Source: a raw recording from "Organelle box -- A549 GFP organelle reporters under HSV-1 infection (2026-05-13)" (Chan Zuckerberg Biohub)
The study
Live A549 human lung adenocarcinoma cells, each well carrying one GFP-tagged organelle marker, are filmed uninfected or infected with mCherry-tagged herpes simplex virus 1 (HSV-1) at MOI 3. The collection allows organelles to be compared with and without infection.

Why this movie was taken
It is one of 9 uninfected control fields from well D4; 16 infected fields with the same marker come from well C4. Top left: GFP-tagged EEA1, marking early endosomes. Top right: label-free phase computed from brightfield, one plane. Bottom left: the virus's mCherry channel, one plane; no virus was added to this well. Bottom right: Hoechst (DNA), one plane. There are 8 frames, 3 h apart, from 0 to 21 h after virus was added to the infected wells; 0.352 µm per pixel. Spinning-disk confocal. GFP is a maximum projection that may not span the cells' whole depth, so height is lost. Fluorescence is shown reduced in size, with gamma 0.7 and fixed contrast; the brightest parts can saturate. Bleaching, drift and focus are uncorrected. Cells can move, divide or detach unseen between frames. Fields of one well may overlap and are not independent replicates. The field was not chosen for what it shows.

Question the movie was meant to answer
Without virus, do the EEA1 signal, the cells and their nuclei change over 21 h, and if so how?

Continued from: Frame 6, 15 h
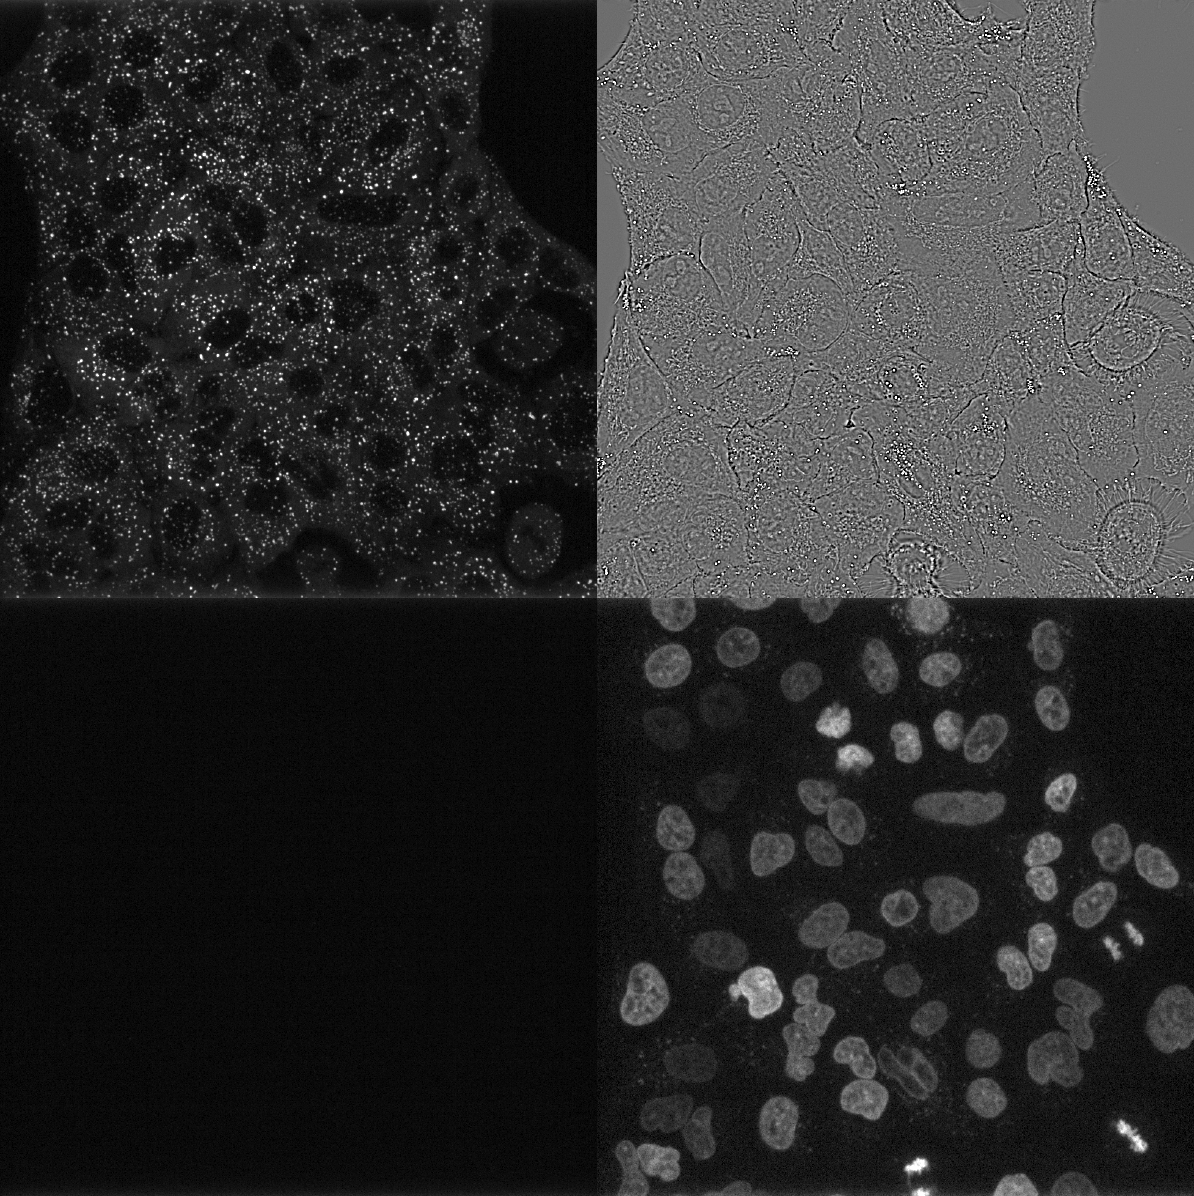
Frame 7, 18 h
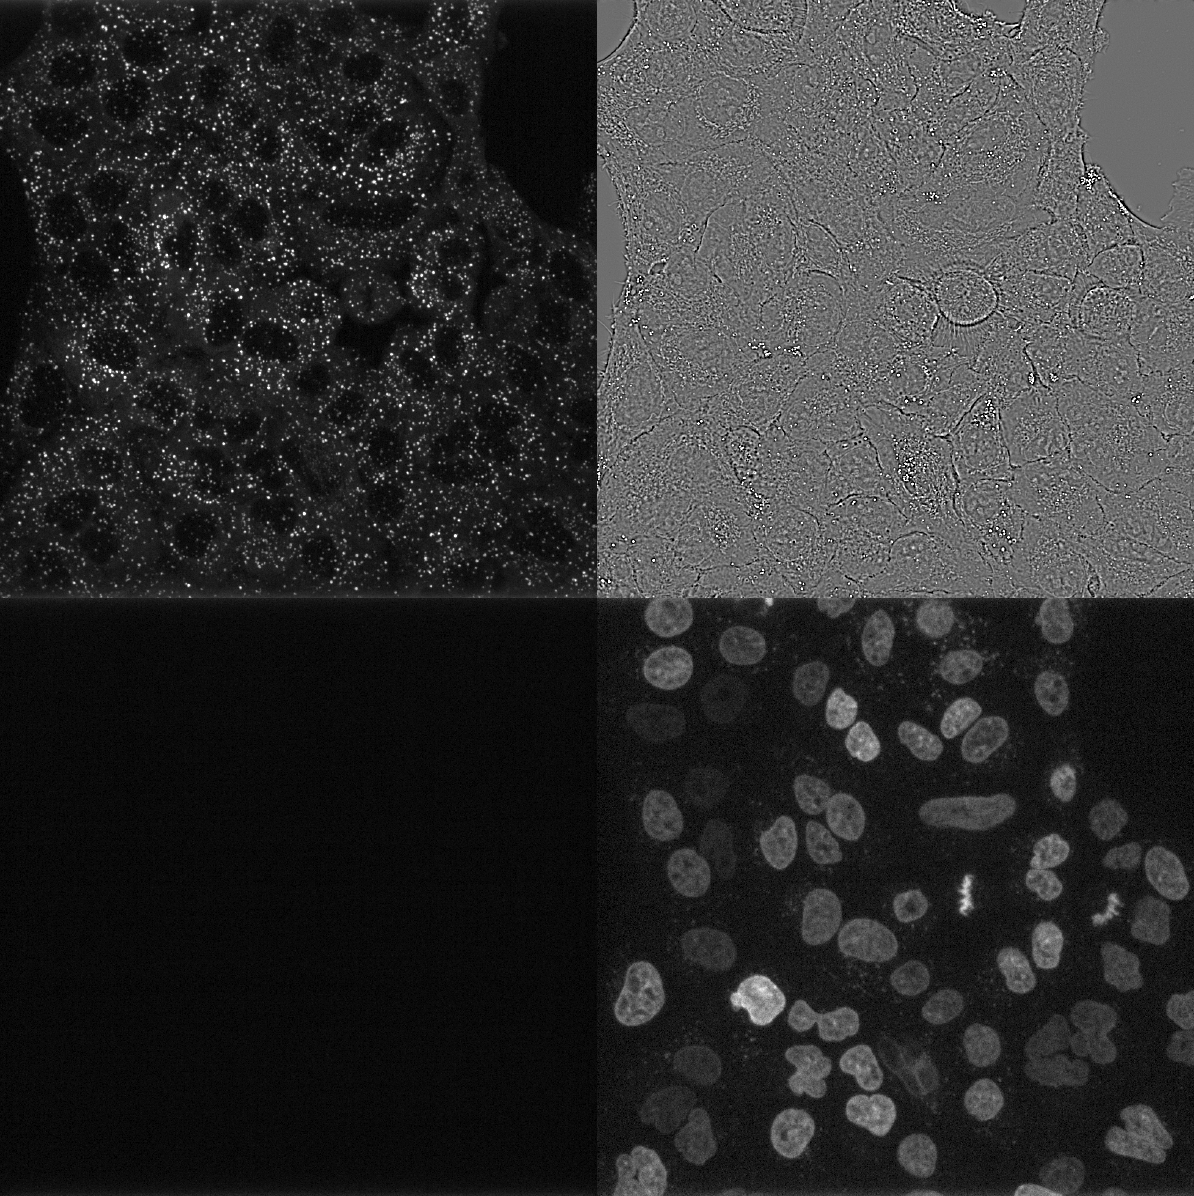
Mitosis continues at 18 h: the 15 h divisions have resolved while new ones begin. The right-edge anaphase has probably yielded two dim, separated nuclei, and a neighbouring interphase nucleus is now a compact plate. The large notched nucleus near the centre has also become a plate, inside a rounded cell with retraction fibres, so nuclear indentation did not prevent mitotic entry. A cell cut by the upper field edge also has retraction fibres and a sliver of bright chromatin, so it is probably mitotic too. Nearer the right free edge, two small, dim nuclei replace one, probably another unseen division. The crumpled upper-middle pair is larger and smoother, consistent with decondensation.

The lower-right metaphase cell has flattened, but its chromatin now forms touching, lobed bodies. They may be apposed daughter nuclei, or segregation or cytokinesis may have failed.

EEA1 puncta are dim in both metaphase cells but sparse only in the right-edge one; the central cell keeps about as many as interphase cells. Dimming of puncta is thus more consistent than their loss. Brighter puncta lie around the nuclei where the 15 h mitotic cells were, supporting recovery within 3 h, although rounding may still contribute.

In the lower-middle cluster a narrow neck joins two nuclear lobes, weakening the suggestion that severing occurred. The micronucleus-like cluster is fainter still, and its cell has become densely granular in phase, suggesting a deteriorating or rounding cell. The blebbed nucleus persists; mCherry stays blank.

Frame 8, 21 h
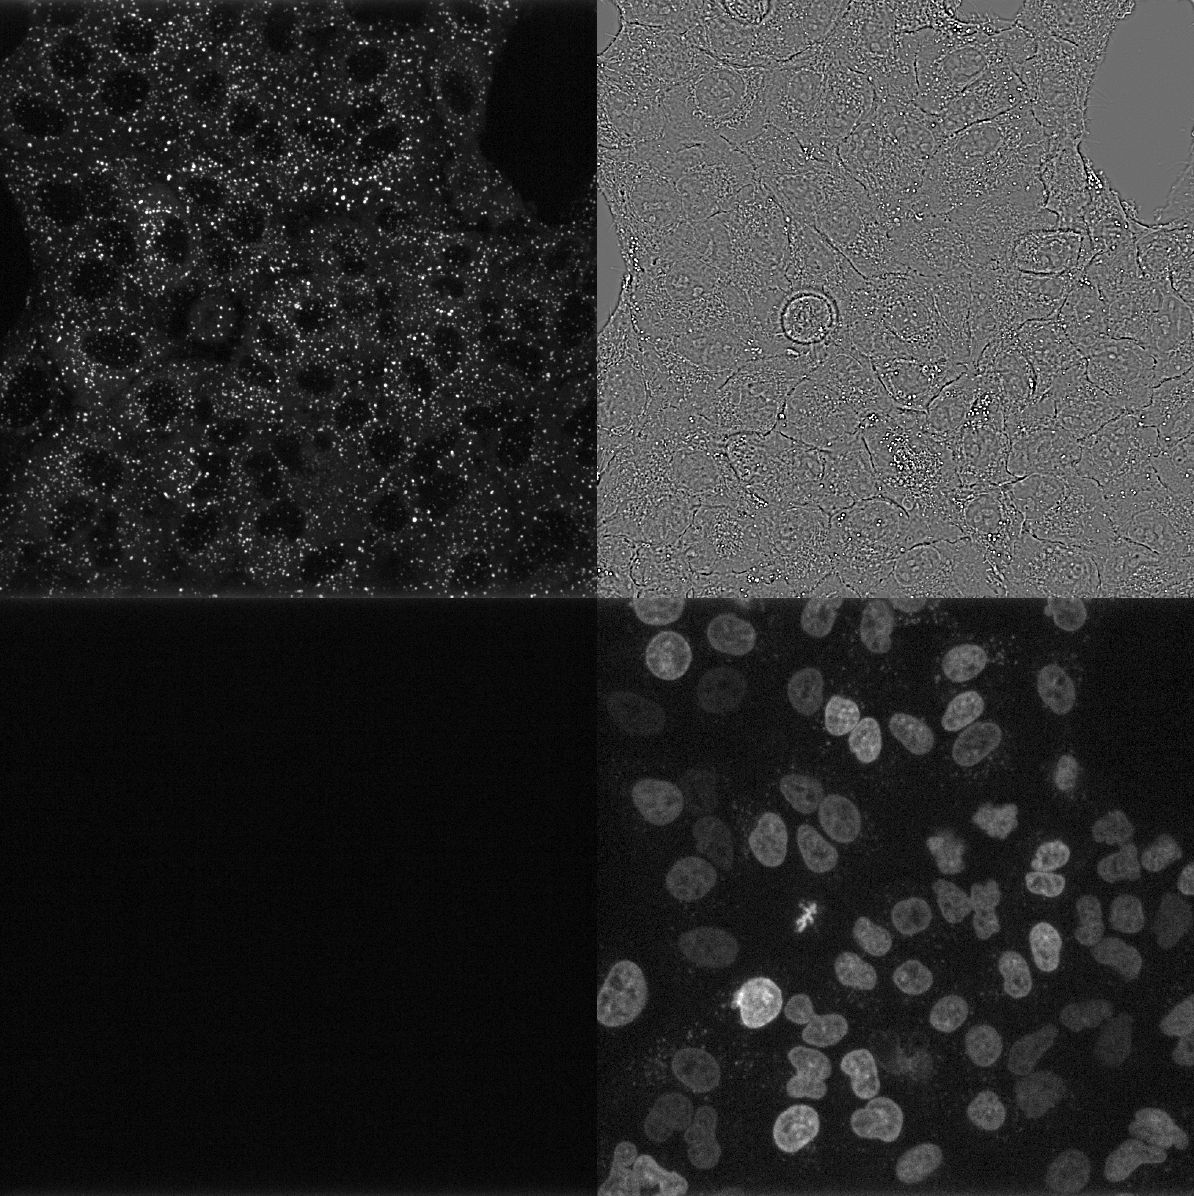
The uninfected cells are still proliferating at 21 h. The central 18 h metaphase has given two lobed, closely apposed nuclei, and the right-edge plate has probably divided too. The long nucleus above the central pair is replaced by two small, crumpled ones, so an extreme shape did not block division. Of two large neighbouring nuclei left of centre, one has probably divided and the other has condensed into irregular chromosomes inside a rounded cell, in prometaphase or early metaphase.

The lower-right lobed bodies now look like two distinct nuclei, favouring apposed daughters over failed segregation, although cytokinesis remains unproven. The blebbed and two-lobed nuclei persist. The micronucleus-like cluster is now only a diffuse haze in a granular cell, so its nuclei have degenerated or left the focal plane.

The newly rounded cell again has few EEA1 puncta, but several are bright, so sparseness and dimming do not always go together in mitosis. Puncta refill the region of the central daughters, which fits reversible reorganisation, with rounding still a possible contributor. Across 21 h, interphase cells retain abundant EEA1 puncta without obvious sustained redistribution: puncta density over the cell-covered area ends where it began, at about 7 per 100 µm². The main changes are cell division and nuclear remodelling. mCherry stays blank, so irregular nuclei, or sparse and dim puncta in rounded cells, cannot alone be taken as HSV-1 effects.

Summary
Uninfected A549 cells take membrane and receptors into early endosomes, which recruit EEA1 through Rab5-GTP and PI3P and use it to tether and fuse vesicles. GFP-EEA1 puncta over a weak cytosolic pool were abundant in interphase cells from 0 to 21 h.

The cells kept cycling. By 3 h, small crumpled nuclear pairs indicated unseen divisions; by 6 h they had enlarged and smoothed, as expected when chromatin decondenses. Mitoses were caught directly at 6 h (anaphase), 9 h (prometaphase), 12 h (metaphase), 15 h (three cells), 18 h (two metaphases, plus a probable mitosis cut by the upper edge) and 21 h (one cell). From 12 h, mitotic cells rounded up and mostly had sparser or dimmer EEA1 puncta without a brighter diffuse pool; puncta surrounded their presumed daughters 3 h later.

The sheet also grew: cell cover rose from about 86% to 97% of the field and nuclei from roughly 55 to a little over 70, although some cells may have moved in. Lobed, blebbed and micronucleus-like forms, all present at 0 h, persisted or changed shape; the micronucleus-like cluster faded from 15 h.

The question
Largely answered for this field. Without virus, interphase EEA1 shows no sustained redistribution: puncta density stays at 6.5–7.1 per 100 µm² of cell-covered area throughout, and mean punctum brightness is nearly unchanged. The diffuse signal falls by about a fifth, mostly by 9 h. The densest local clusters weaken slightly by 6 h and partly recover. Uncorrected bleaching and focus prevent either being read as lost EEA1. A second field of this well also keeps its puncta density.

The cells clearly change. They proliferate and spread (3–21 h), and nuclei condense, divide, re-expand and deform; they become more crowded and often smaller. Hoechst falls overall, so absolute dimming alone is not biological evidence. EEA1 puncta change in mitotic cells at 12, 15, 18 and 21 h, and normal-looking puncta lie around presumed daughters at 15, 18 and 21 h. mCherry stays blank. In one infected field of the same marker, puncta density falls more than tenfold as mCherry rises and cells retract, so the stable control is informative. One field at 3 h spacing cannot give division rates, and one infected field does not establish the HSV-1 effect.

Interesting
1. EEA1 in mitosis. Endosomes may shrink or hold less EEA1. PI3P loss detaches EEA1 in other cells (PMC12162657), and CDK1 phosphorylation lowers activity of the PI3P kinase VPS34 (PMC6358306). Yet the diffuse pool did not rise, the 9 h prometaphase cell and one 18 h metaphase cell kept normal puncta numbers, and the 21 h cell kept bright puncta. Confidence is moderate that puncta change and low on cause, because rounding may lift endosomes out of the projection. Full-depth stacks every few minutes with a PI3P probe and a second early-endosome marker would test it.

2. Heritably dim nuclei. Two Hoechst-dim nuclei on the left at 0 h appear to become four by 12 h: one divided by 6 h and the other was in prometaphase at 9 h. All four are still dim at 21 h, at roughly a quarter to under half of the typical nuclear brightness. The 9 h chromosomes were also far dimmer than other mitotic chromatin, so low dye content fits better than nuclear height alone. Dye export by ABCG2 could explain it: A549 contains a Hoechst-excluding side population with raised ABCG2 (PMC2234429, PMC6000669). Confidence is moderate for inheritance and low for ABCG2. An ABCG2 inhibitor, z-stacks and lineage tracking would test it.

3. The micronucleus-like cluster. Its round bodies last to 12 h without a clear division. From 15 h it fades relative to a neighbouring nucleus, by 18 h its cell is densely granular in phase, and by 21 h only a haze remains. Progressive fading over three frames with granularity suggests deterioration, but rounding or nuclear displacement out of focus could look similar. Confidence is low; lamin, cGAS, p21 and caspase markers with z-stacks and longer filming would help.

